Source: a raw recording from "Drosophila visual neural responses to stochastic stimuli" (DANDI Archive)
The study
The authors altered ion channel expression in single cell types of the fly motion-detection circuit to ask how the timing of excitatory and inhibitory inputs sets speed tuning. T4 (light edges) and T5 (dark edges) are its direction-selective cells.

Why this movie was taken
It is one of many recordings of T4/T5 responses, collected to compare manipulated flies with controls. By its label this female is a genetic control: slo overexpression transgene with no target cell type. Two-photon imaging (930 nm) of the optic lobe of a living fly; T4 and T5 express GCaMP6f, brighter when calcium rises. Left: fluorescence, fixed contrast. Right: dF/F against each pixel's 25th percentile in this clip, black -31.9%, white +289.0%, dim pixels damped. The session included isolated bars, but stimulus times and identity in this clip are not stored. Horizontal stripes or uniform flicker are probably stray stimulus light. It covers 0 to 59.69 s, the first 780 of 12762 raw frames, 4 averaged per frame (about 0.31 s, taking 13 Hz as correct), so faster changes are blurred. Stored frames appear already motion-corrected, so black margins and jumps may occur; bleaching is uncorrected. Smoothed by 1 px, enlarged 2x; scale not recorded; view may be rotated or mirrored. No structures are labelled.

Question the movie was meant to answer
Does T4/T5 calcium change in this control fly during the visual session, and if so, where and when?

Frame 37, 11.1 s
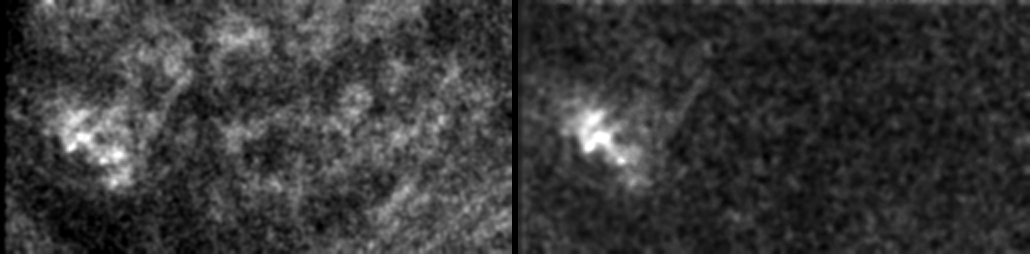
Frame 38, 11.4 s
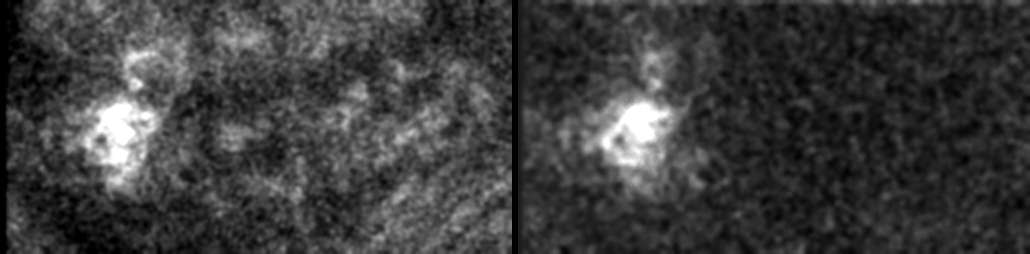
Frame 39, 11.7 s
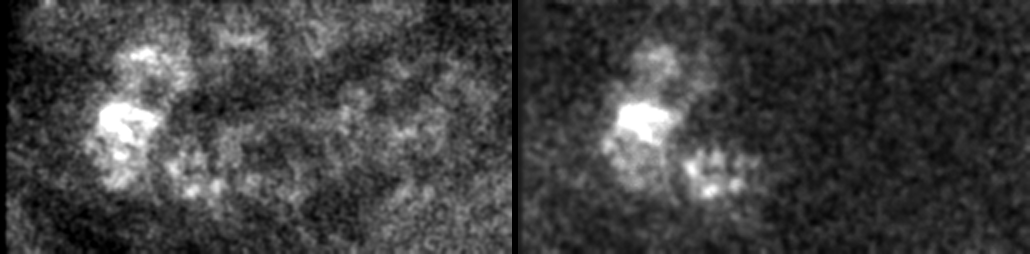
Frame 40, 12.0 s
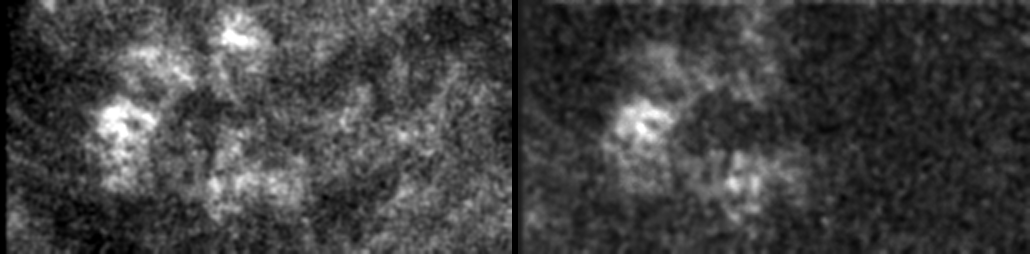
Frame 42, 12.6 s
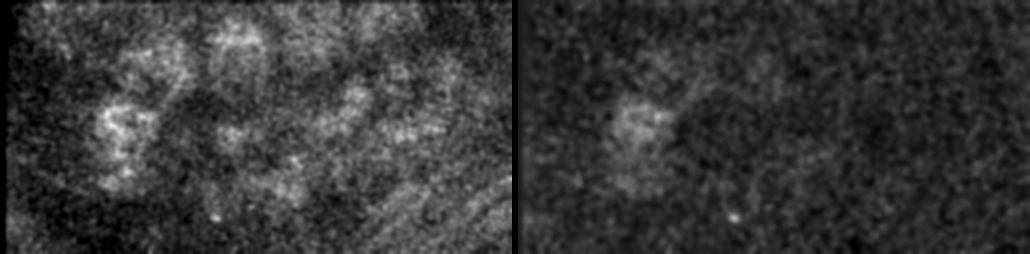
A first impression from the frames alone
Different neurites at similar depth respond to opposite sweep directions, while the left cluster joins both. Seen: activity runs from the outer margin inward at 11-12 s and 23-24 s, and from deep to outer at 34 s and 46 s. The inner patch fires only in the outward sweeps (33.8, 46.2 s), although its resting fluorescence is visible throughout. The separate spots below it fire strongly only in the inward sweeps (11.7-12.3, 24.0-24.3 s). Known: T4/T5 subtypes prefer different directions and end in different lobula plate layers. Inference: the two sites may be oppositely tuned subtypes viewing similar points in space, with the left cluster holding both types or being less selective. Direction is confounded with time, because both inward sweeps come before both outward ones, so axial drift could mimic part of the selectivity.

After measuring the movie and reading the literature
Neighbouring fly motion-cell regions prefer opposite directions
In a living fly's motion-detecting cells, two neighbouring patches light up mainly for opposite sweep directions, as textbooks predict, and a similar arrangement passes a position-shuffle test in four of the five other flies examined.

The decisive test, showing the same directions in another order, cannot be run here: each of six excerpts holds the same four events once, and only 780 of 12762 raw frames are available. What follows is bounded by that.

T4 and T5 cells report motion direction, and subtypes preferring different directions end in different lobula plate layers. In this fly, four calcium waves cross the left half of the field, two left to right and then two right to left (rho +0.92, +0.93, -0.94, -0.97) [12]. The inner patch answers mainly the outward waves (0.29, 0.26, 1.35, 1.75 dF/F) and the deeper spots mainly the inward ones (deep2: 1.24, 1.74, 0.19, 0.34) [12]. Preferred responses exceed the largest quiet-window value in 6 of 6 cases [22]; "only" is too strong, since the inner patch and deep1 also respond weakly the other way. Of 320 clearly signed pixels, 299 keep their direction preference across both event pairs [30].

Across flies the result is good but not perfect. Agreement between the two pairs beats a position-shift null in 5 of 6 movies, this one included (p = 0.014), and misses it in movie 2 (p = 0.068) [30]. Event times match in all six [16]. The E1-E4 and E2-E3 latency reversals are negative in all six, but E1-E3 or E2-E4 reversals are weak in four of the others [30].

Drift is unlikely in this fly, where quiet images correlate at 0.973 or better [22], and in movie 5; four others are less stable [30], so I no longer use all six against drift. Drift would also have to raise one region while lowering its neighbour. Opposed T4/T5 layers are my explanation, about 85%; the layers, the subtypes and the stimulus are inferred.

The left cluster joins all four events, as the first reader said. In the second pair it splits into opposed halves [28]; in the first it looks almost unselective, partly through clipping (74% of 38 little-clipped tiles still do) [28]. I had proposed a tonic, weakly directional signal on top. That link is seen in the first pair here (rho -0.59), is weak in the second (-0.13) and is absent or slight in the other five movies [30]. It stays one reading at about 40%; mixed subtypes or another neuropil fit as well.

The source paper could not be opened [11, 18]; its record takes direction selectivity as a premise [4]. The nearest paper opened, PMC8769539, already shows opposed adjacent layers in T4/T5 terminals with the same indicator [27], and PMC5047565 shows direction-specific sublayers [23]. Nothing about the two sites is new. The finding is sound, ordinary biology and scores low.

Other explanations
1. Axial drift or elapsed time (about 5%). For: direction and time are fully confounded in 6 of 6 movies; quiet-window correlations fall to 0.57-0.89 at their lowest in movies 2, 3, 4 and 6 [30]. Against: main movie 0.973 and movie 5 0.959 at their lowest [22, 30]; neighbouring regions change in opposite senses; the inner patch steps (0.29, 0.26, 1.35, 1.75) [12].
2. Stimulus-order or adaptation effects (about 4%). For: same order in all. Against: hard to raise one region while lowering its neighbour.
3. Polarity rather than direction at the two sites (about 2%). For: the polarity contrast (E1-E2 against E3-E4) agrees at rho 0.24-0.44 in the five other movies, so polarity matters there. Against: 0.00 in the main movie, where direction gives 0.73 [30].
4. Opposed responses in another neuropil, or dendrites rather than terminals (about 4%). No structure is labelled.
For the left cluster: mixed subtypes below resolution or another neuropil (about 45%); against mixture alone, pair 2 separates it [28]. Display clipping as main cause (about 15%): up to 45% of its pixels clip in one frame [22], but 74% of little-clipped tiles are also weakly selective [28].

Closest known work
Nearest: PMC8769539 (opened, passages read [27]): GCaMP6f in T4/T5 terminals, ON and OFF edges, one subtype per lobula plate layer, adjacent layers with opposite tuning, retinotopic maps. Same indicator, cells and result; it has known stimuli and identified layers. Nothing about the two sites is left as new. Left over: a slow, weakly directional signal in one cluster of one fly, with no repeat.
PMC5047565 (opened, passages read [23]): GCaMP5, gratings, cardinal directions activate specific sublayers.
PMC13211874 (opened, passages read [24]): T4/T5 pixels sorted by contrast and layer; full-field flash responses reported. Differs: C2/C3 block.
PMC5582866 and PMC6361130 (not opened, abstracts only [15]): four subtypes, four directions; one layer each.

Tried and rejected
Run now [30]: spatial-shift null per movie (passes in 5 of 6, fails in movie 2); jump frames masked in movies 3, 4, 6 (3, 28, 2 frames; direction agreement survives); polarity pairing; tonic/selectivity relation in other flies (not repeated, so that reading was downgraded).
Withdrawn: the earlier statement that drift is ruled out by all six flies, because four of them have less stable images [30].
Rejected: noise at the preferred events [12, 22]; the word "only" [12, 22]; left cluster as uniformly unselective [28].
Not run: reversed sweep order, the remaining raw frames (only 780 of 12762 are here), stimulus alignment, subtype-specific lines. A possible fifth event starts at the outer margin at 59.7 s [5] but the clip ends.
Could processing produce it? Averaging 4 frames blurs order within about 0.3 s, while the waves last about 1 s; the excerpt leaves one event of each kind; clipping compresses left-cluster peaks. Opposite changes were measured in the fluorescence panel, so the dF/F display did not create them. Single-plane imaging can mix depths.

